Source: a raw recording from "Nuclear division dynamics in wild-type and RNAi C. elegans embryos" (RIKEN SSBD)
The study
A collection of 3D time-lapse recordings of early C. elegans embryos, either wild type or with one gene silenced by RNAi, made to measure nuclear division dynamics.

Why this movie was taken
It is one recording of many, and it was not picked for what it shows, so it may be uneventful. The embryo is from the RNAi group for pie-1 (Y47D3A.d); wild-type (N2) recordings in the same collection serve for comparison. Imaging is label-free DIC: there is no fluorescent marker, and contrast comes from differences in optical path. The six panels are six focal planes of the same embryo, 3.5 µm apart, in reading order (top row left to right, then bottom row), so a nucleus can pass from one panel to the next. Scale 0.158 µm per pixel. There are 180 frames, 40 s apart, from 0 to 119.3 min; no clock is printed. Time since fertilisation is not recorded and anterior is not marked. Each frame was shrunk and divided by its median brightness, so overall brightness changes over time cannot be read. 25 frames are missing and appear black; they are gaps in this copy, not events.

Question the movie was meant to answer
When and where do nuclei divide in an early embryo after RNAi of pie-1, and does this differ from wild type?

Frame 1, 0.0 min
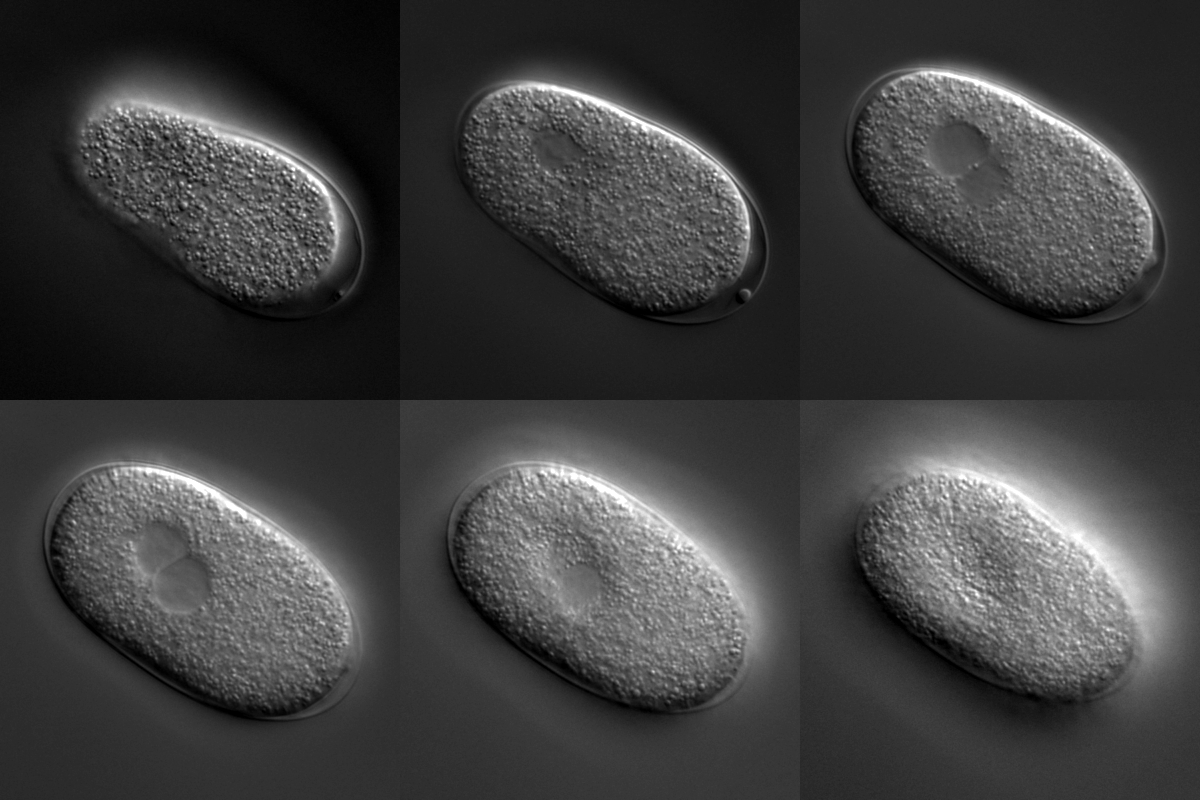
The embryo is a one-cell zygote approaching its first mitosis: the egg and sperm pronuclei have met, away from the cell centre, but have not joined. They appear as two smooth, granule-free discs pressed together, spread over the middle focal planes, with yolk granules and other organelles giving the surrounding cytoplasm its grain. Both nuclear outlines are still intact, so the envelopes have not broken down.

In wild type, pronuclei meet in the posterior half, then centrosomes and microtubules move the pair to the centre and rotate it onto the long axis. PAR polarity then makes the first division unequal, giving a larger anterior AB and a smaller posterior P1. Here the pair lies off-centre, so centring is probably still under way, and a small round body, probably a polar body, sits under the eggshell at the far end. Since polar bodies usually mark the anterior, the pronuclear end is probably posterior. A shallow dent in one flank may be a relaxing pseudocleavage furrow.

PIE-1 is a maternal zinc-finger protein that is inherited by the germline (P) cells and keeps transcription off there. Without it, P2 takes on an EMS-like somatic fate (PMC8131105). The RNAi may therefore leave the first divisions normal, with differences in timing or position most likely among P2's descendants. Knockdown efficiency cannot be judged from this frame.

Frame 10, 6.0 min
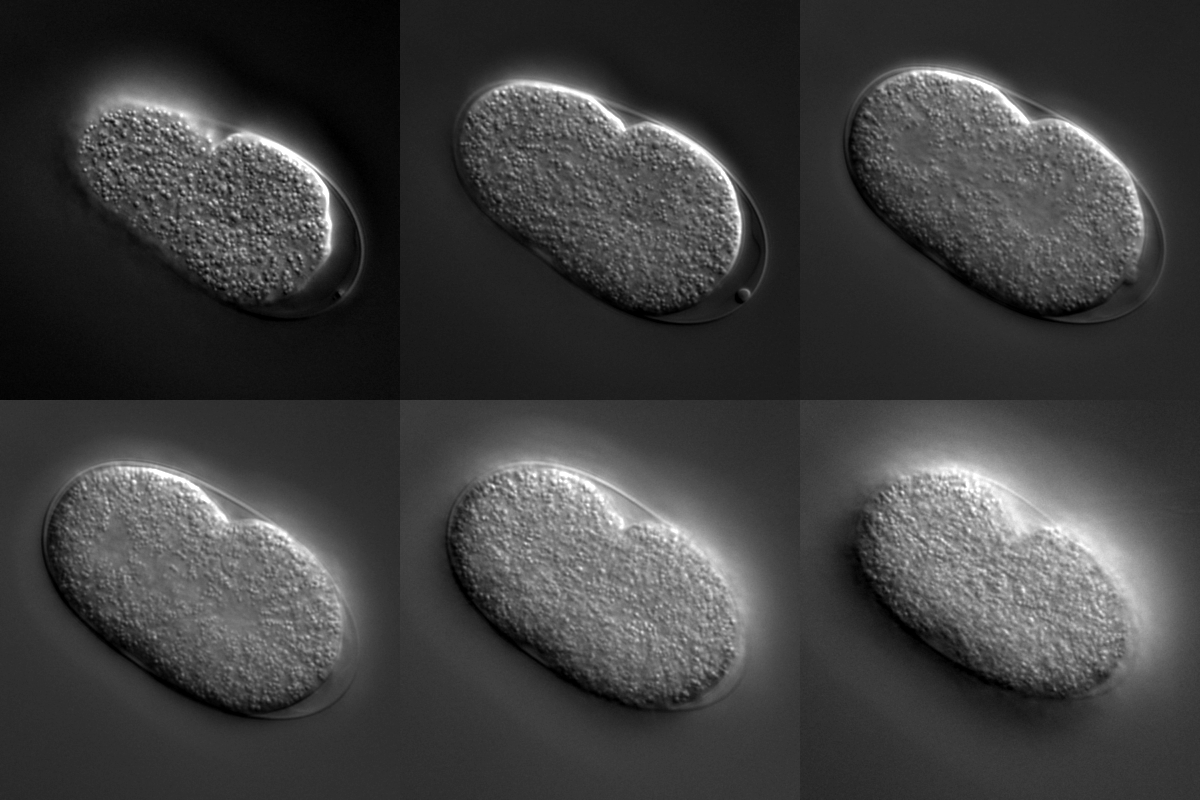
The zygote has gone from pronuclear meeting through mitosis into cytokinesis. The pronuclear pair reached the cell centre by 1.3 min, as expected from microtubule-driven centring. The dent in the flank smoothed out over the same period, which supports a relaxing pseudocleavage furrow.

The nuclear discs faded between about 2.7 and 4 min as the envelopes broke down. The spindle then formed along the long axis, and by now its poles appear as two granule-poor areas, probably centrosomal asters excluding yolk. The pole at the presumed posterior end lies nearer the cortex, as expected if PAR-dependent cortical forces, probably dynein-based, pull harder there.

By 6 min the actomyosin ring has cut a furrow from one flank only, slightly nearer that end, so P1 should be smaller than AB. One-sided ingression is common in wild-type zygotes too. Nothing here points to a pie-1 defect.

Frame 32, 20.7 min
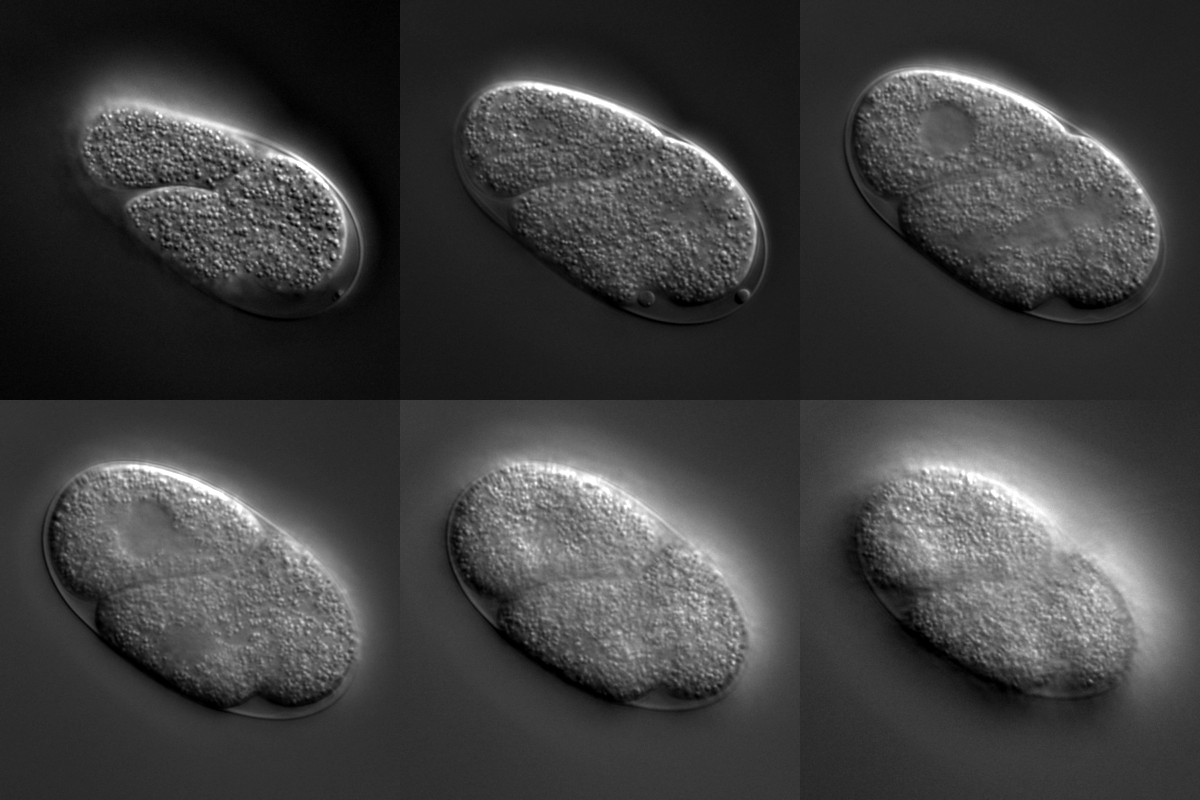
AB has entered its second mitosis ahead of P1, and its division is now setting the dorsoventral axis. The first furrow closed by 8.7 min, leaving P1 smaller than AB. Both cells rebuilt round, granule-free interphase nuclei that were large by 13.3 min. The AB nucleus lost its sharp outline by 18 min, and AB is now in cytokinesis, furrowing from the flank away from P1. P1 still holds a nuclear disc, so it has not reached anaphase.

In wild type P1 also lags by about two minutes, partly because AB inherits more PLK-1 and P1 has a stronger replication-checkpoint delay. The order here supports the assigned polarity.

Since 18 min, the AB–P1 boundary has swung from transverse to oblique. The elongating AB probably ran out of room in the eggshell, pushing one daughter alongside P1. That daughter should become ABp and mark dorsal, leaving ABa anterior. No pie-1 defect is apparent yet.

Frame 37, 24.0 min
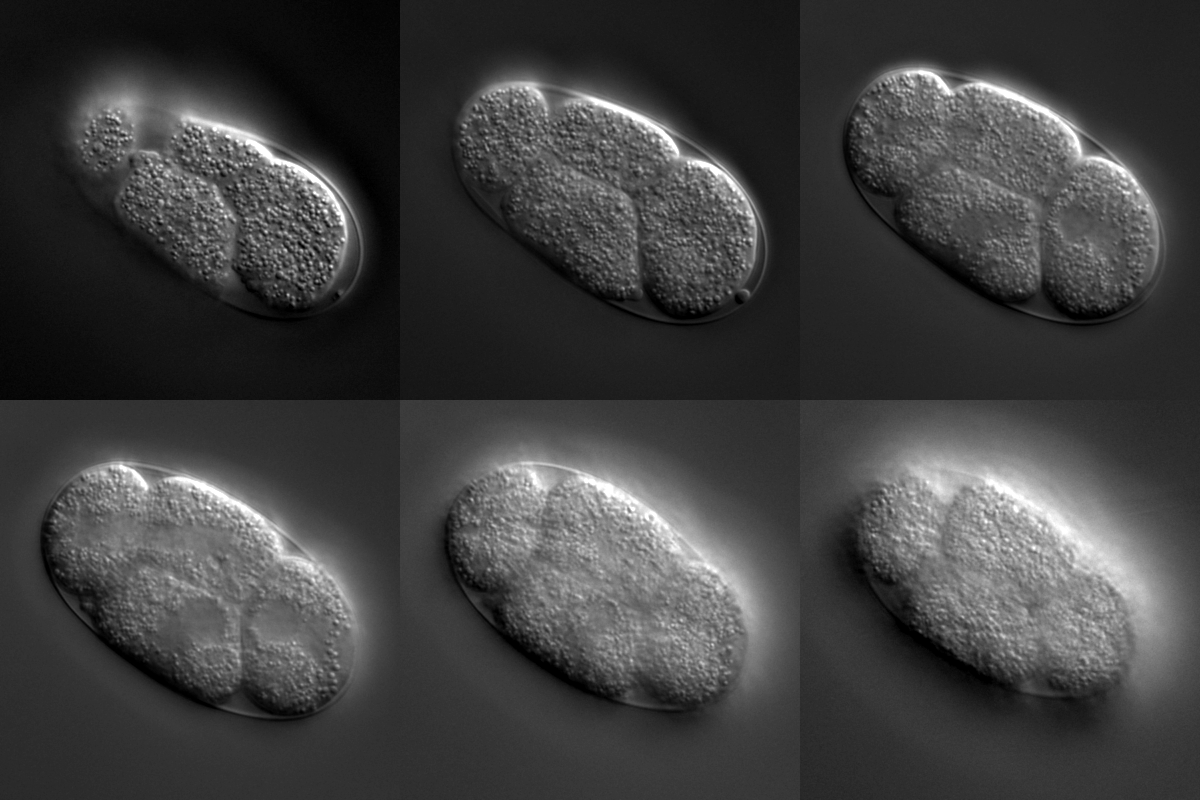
The embryo is passing from two cells to four, as AB finishes dividing and P1 follows about three minutes later. AB's furrow deepened quickly, and by 22 min a boundary separated its daughters in most planes. Both now show granule-free discs on either side of it, so their nuclei are reforming.

P1's nuclear disc lost its outline between about 21.3 and 22 min. At 22.7 min a granule-poor spindle region lay along P1's long axis, and by 24 min a furrow was separating a smaller posterior P2 from a larger EMS. The furrow looks incomplete in the middle planes, where a clear band, probably the spindle midzone, still crosses it.

The arrangement is close to wild type: ABa anterior, EMS and ABp on opposite flanks, P2 posterior. ABp's posterior end meets P2, the contact that in wild type allows Notch signalling. PIE-1 would now normally be concentrated in P2, so any effect on P2's fate should show later. These divisions show no obvious defect.

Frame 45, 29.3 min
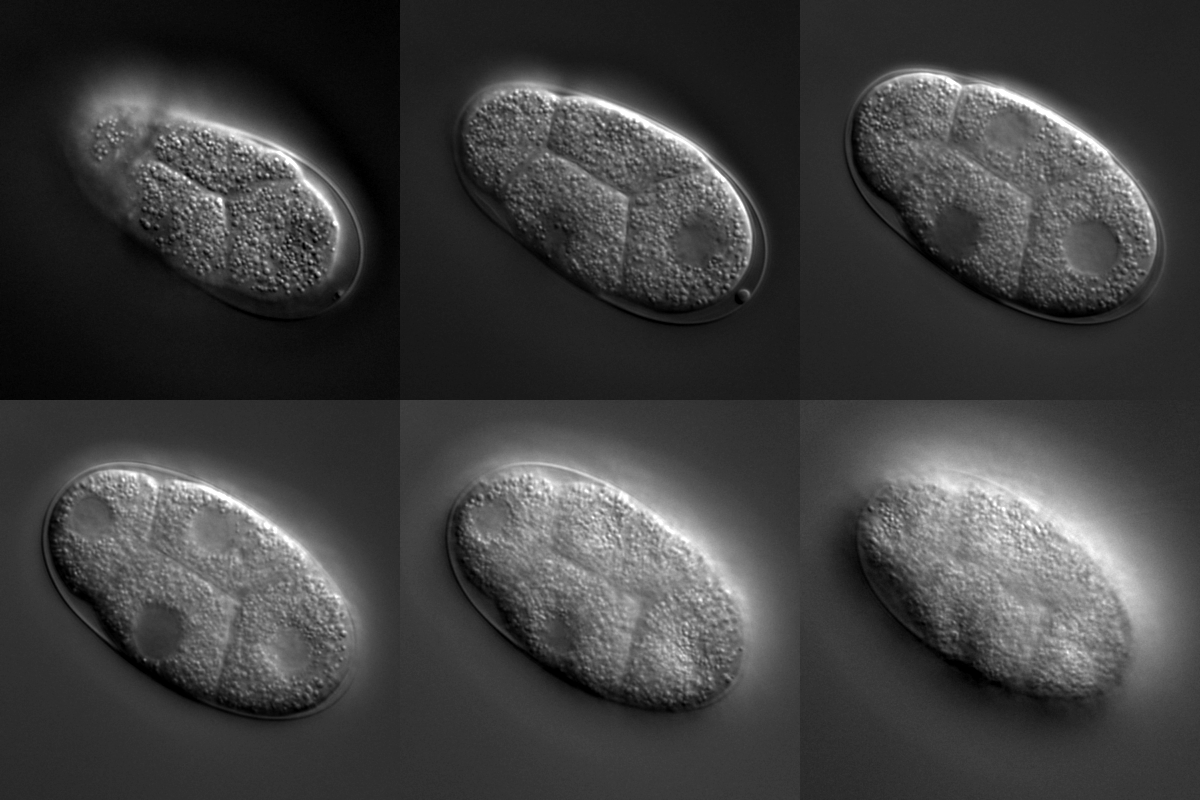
The embryo is in the middle of its four-cell stage, and all four cells are now in interphase, probably copying DNA before the next round. A boundary separated P2 from EMS by 24.7 min, so P1's cytokinesis finished quickly. P2 then rebuilt a round nucleus by about 26 min and EMS a distinct one by about 27 min. The ABa and ABp nuclei re-formed earlier and have swelled into large, granule-free discs, probably by importing protein as chromatin decondenses. None has lost its outline, so no new mitosis has begun.

The cells have also stopped rounding up. The notch between ABa and EMS closed by 26 min and the one between EMS and P2 by 29.3 min, leaving straight shared boundaries. Falling mitotic cortical tension, with cadherin adhesion, probably explains this.

ABp and P2 both touch EMS. In wild type, P2 sends Wnt to EMS at this stage to polarise it. Nuclei and arrangement still look normal, though P2's fate cannot be read from them.

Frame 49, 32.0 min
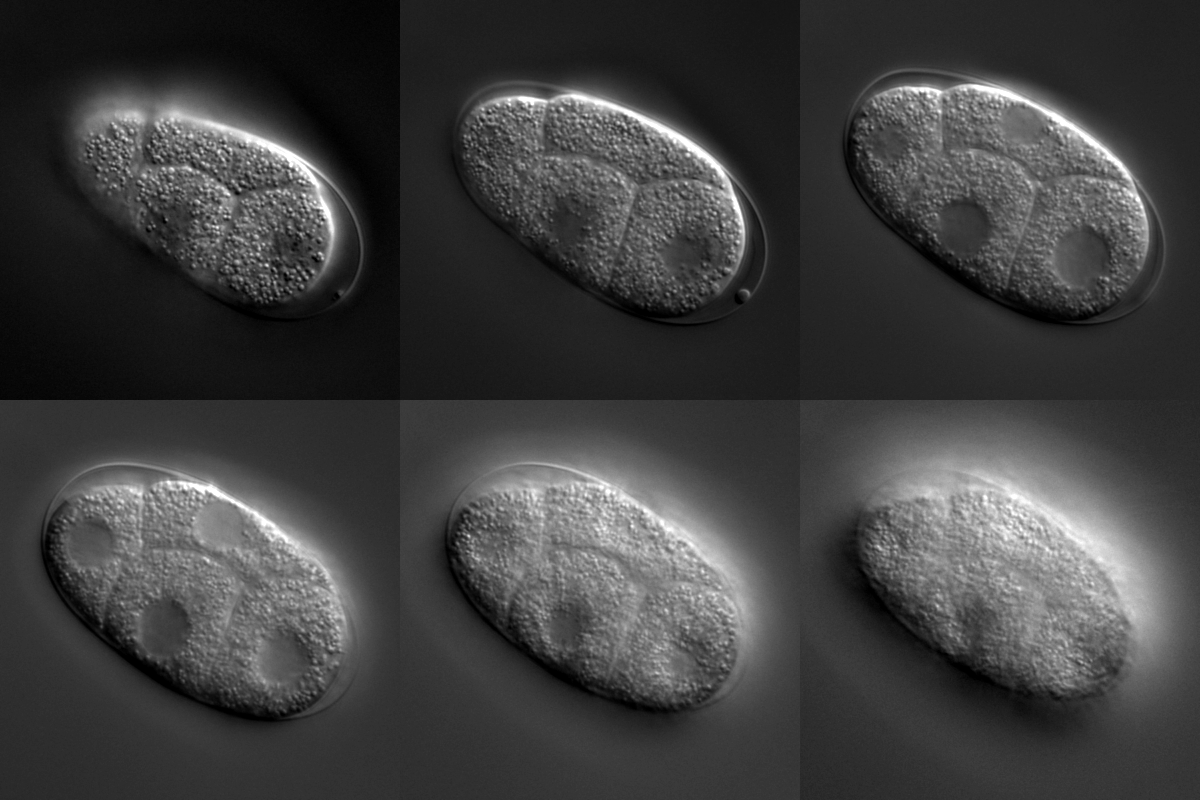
ABa and ABp are approaching their next mitosis and have begun to round up again, with all four nuclei still intact. ABp has changed most: its nearly straight border with EMS was already bending at 30 min and is now a clear dome pushing into EMS. ABa also bulges more, reopening a shallow notch with EMS and leaving more space under the eggshell.

EMS flattens as its neighbours bulge, which suggests that the AB cells have the stiffer cortex, probably because actomyosin tension rises as they near mitosis. This fits the wild-type order, in which ABa and ABp divide nearly together, before EMS and then P2. Weaker adhesion between the cells could produce similar bulging.

The P2 nucleus has shifted toward the ABp side, and the EMS nucleus slightly toward its outer cortex. Centrosomes and microtubules may be moving them, but changes in cell shape could too. The cycle order cannot yet be confirmed, and no pie-1 effect is evident.

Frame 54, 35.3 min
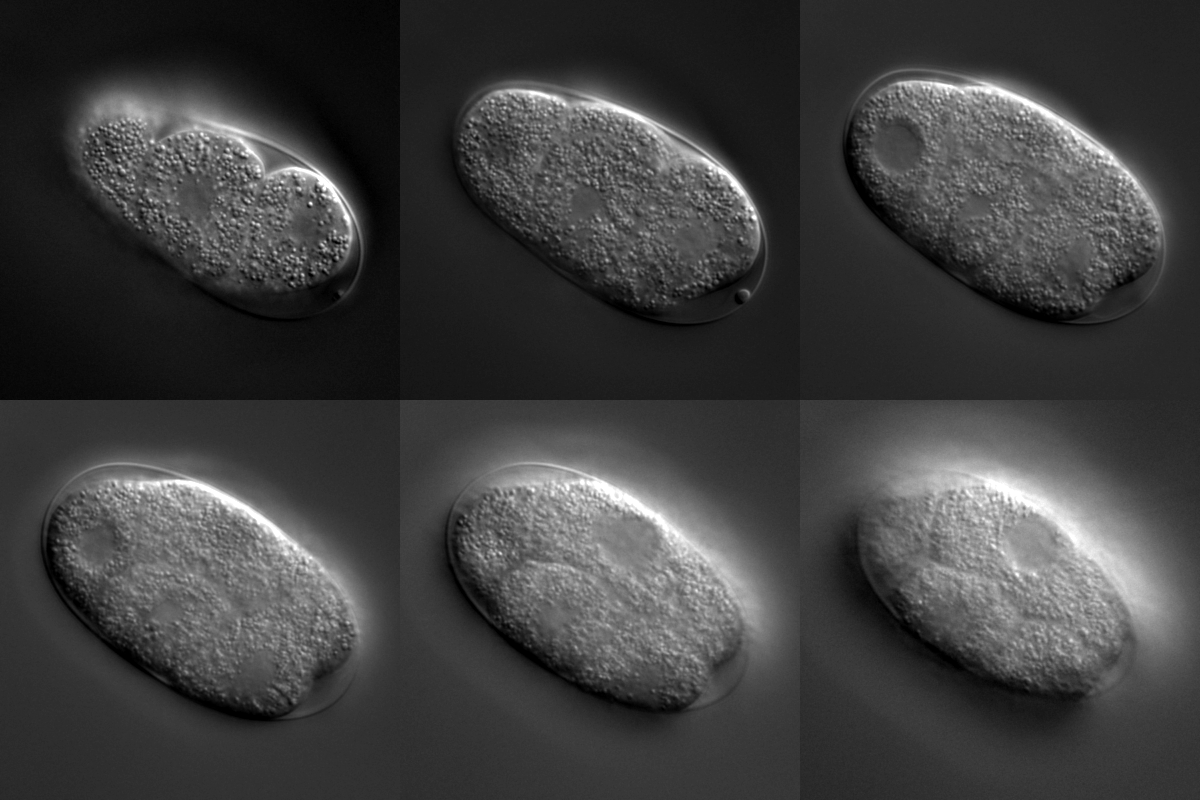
ABa and ABp have entered mitosis together, and the cells have rolled inside the eggshell. Both AB nuclei shrank and blurred from about 33.3 min and lost their outlines by 34.7 min, while EMS and P2 keep intact nuclei. This confirms that the AB cells lead, as in wild type.

Between 34.7 and 35.3 min EMS dropped from the flank into the deeper planes, its nucleus moving from the middle planes to the last two. ABa and ABp swung up to fill that flank. The polar body and shell outline stayed put, so the embryo turned about its long axis within the shell.

Granule-poor areas, probably spindle poles, now lie at different depths in both AB cells. Wild-type ABa and ABp divide roughly left-right; spindles elongating along a depth limited by the mount probably drove the roll. A new dent at ABa's anterior end may be a starting furrow or just deformation. Similar rolls occur in compressed wild-type embryos, so this is not evidence of a pie-1 effect.

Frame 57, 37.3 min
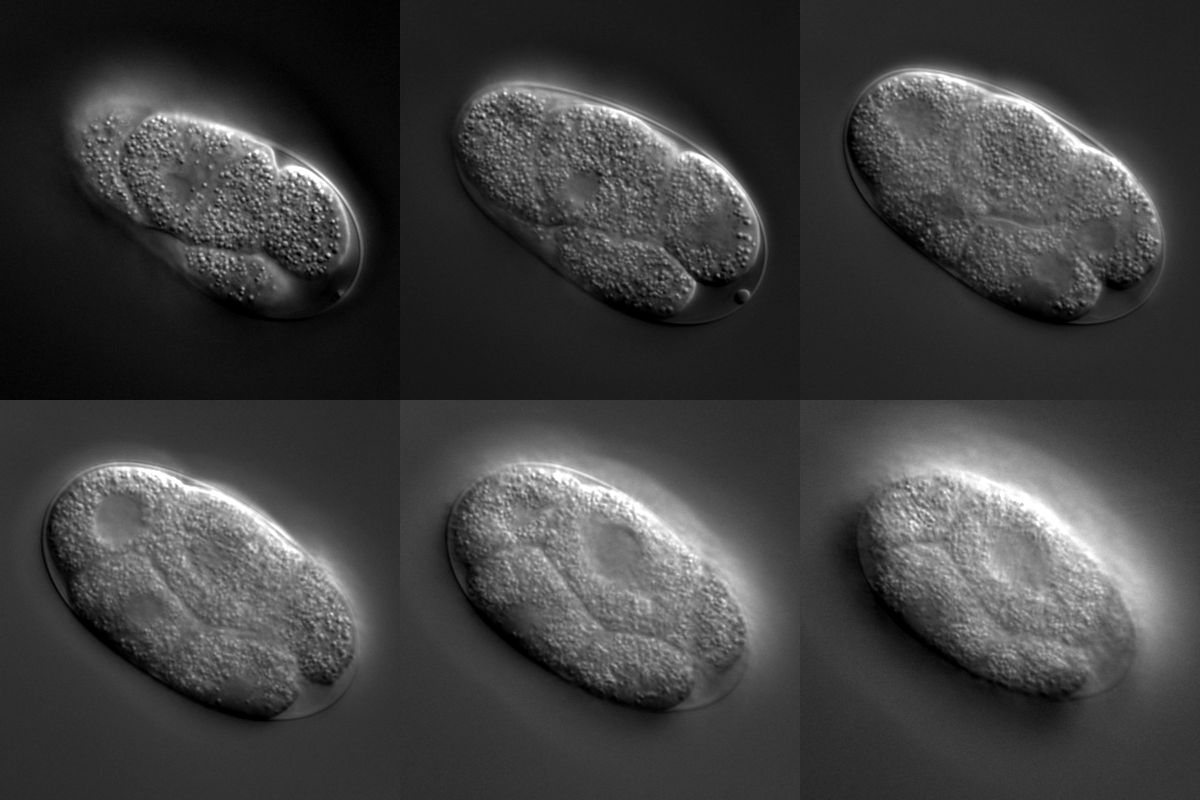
The embryo has reached six cells: ABa and ABp have both divided, while EMS and P2 remain in interphase or prophase. The anterior dent, uncertain at 35.3 min, deepened by 36 min into a cleft separating ABa's daughters, so it was a furrow. By 36.7–37.3 min clear boundaries outline ABp's daughters, one in the first planes and the other deeper on the opposite flank. Granule-free discs now lie on both sides of ABa's furrow and in each ABp daughter, so their nuclei are reforming.

In both pairs the sister in the first planes lies further anterior. Wild-type left sisters tilt forward at this division, probably through chiral cortical flows; if plane one is nearest the viewer and unmirrored, these are ABal and ABpl, showing normal handedness.

EMS keeps a large intact nucleus, probably close to mitosis. P2's intact nucleus has shifted about one plane deeper, probably as the cells repacked. Still no pie-1 defect is apparent.

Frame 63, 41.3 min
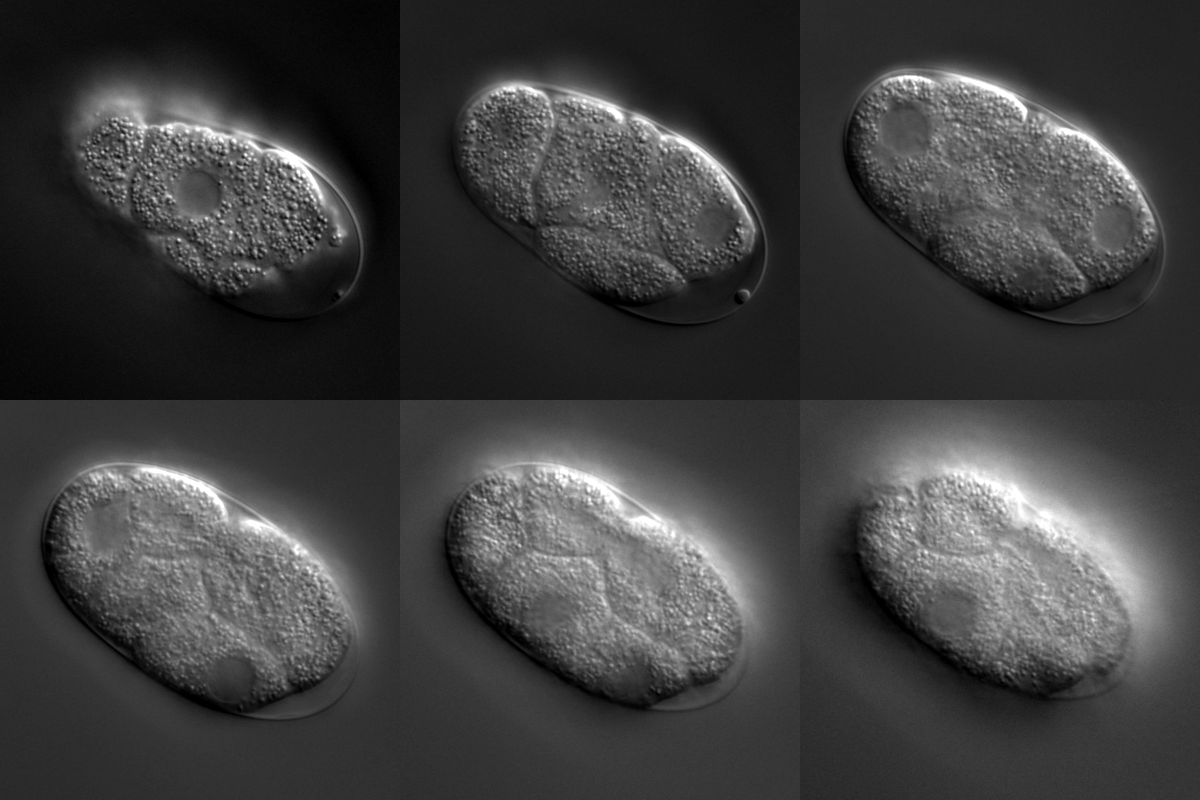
EMS has gone through mitosis and is now in cytokinesis, taking the embryo from six cells toward seven. Its large nucleus lost definition from about 38 min and was gone by 40 min, about five minutes after the AB nuclei broke down. By 41.3 min a notch has cut into EMS's outer flank and its inner border has bent into a step, though a continuous partition is not yet clear.

The furrow crosses the long axis, setting MS toward the polar body and E beside P2. In wild type, Wnt and Src signals from P2 turn the EMS spindle this way and specify E as gut; this orientation suggests the spindle cue still works, but does not show E's fate.

The four AB granddaughters now have sharply outlined interphase nuclei, and ABa's daughters have closed much of their anterior cleft as they relax. P2's nucleus, now about one plane shallower, remains intact, so EMS-before-P2 order is preserved. No pie-1 effect is evident.

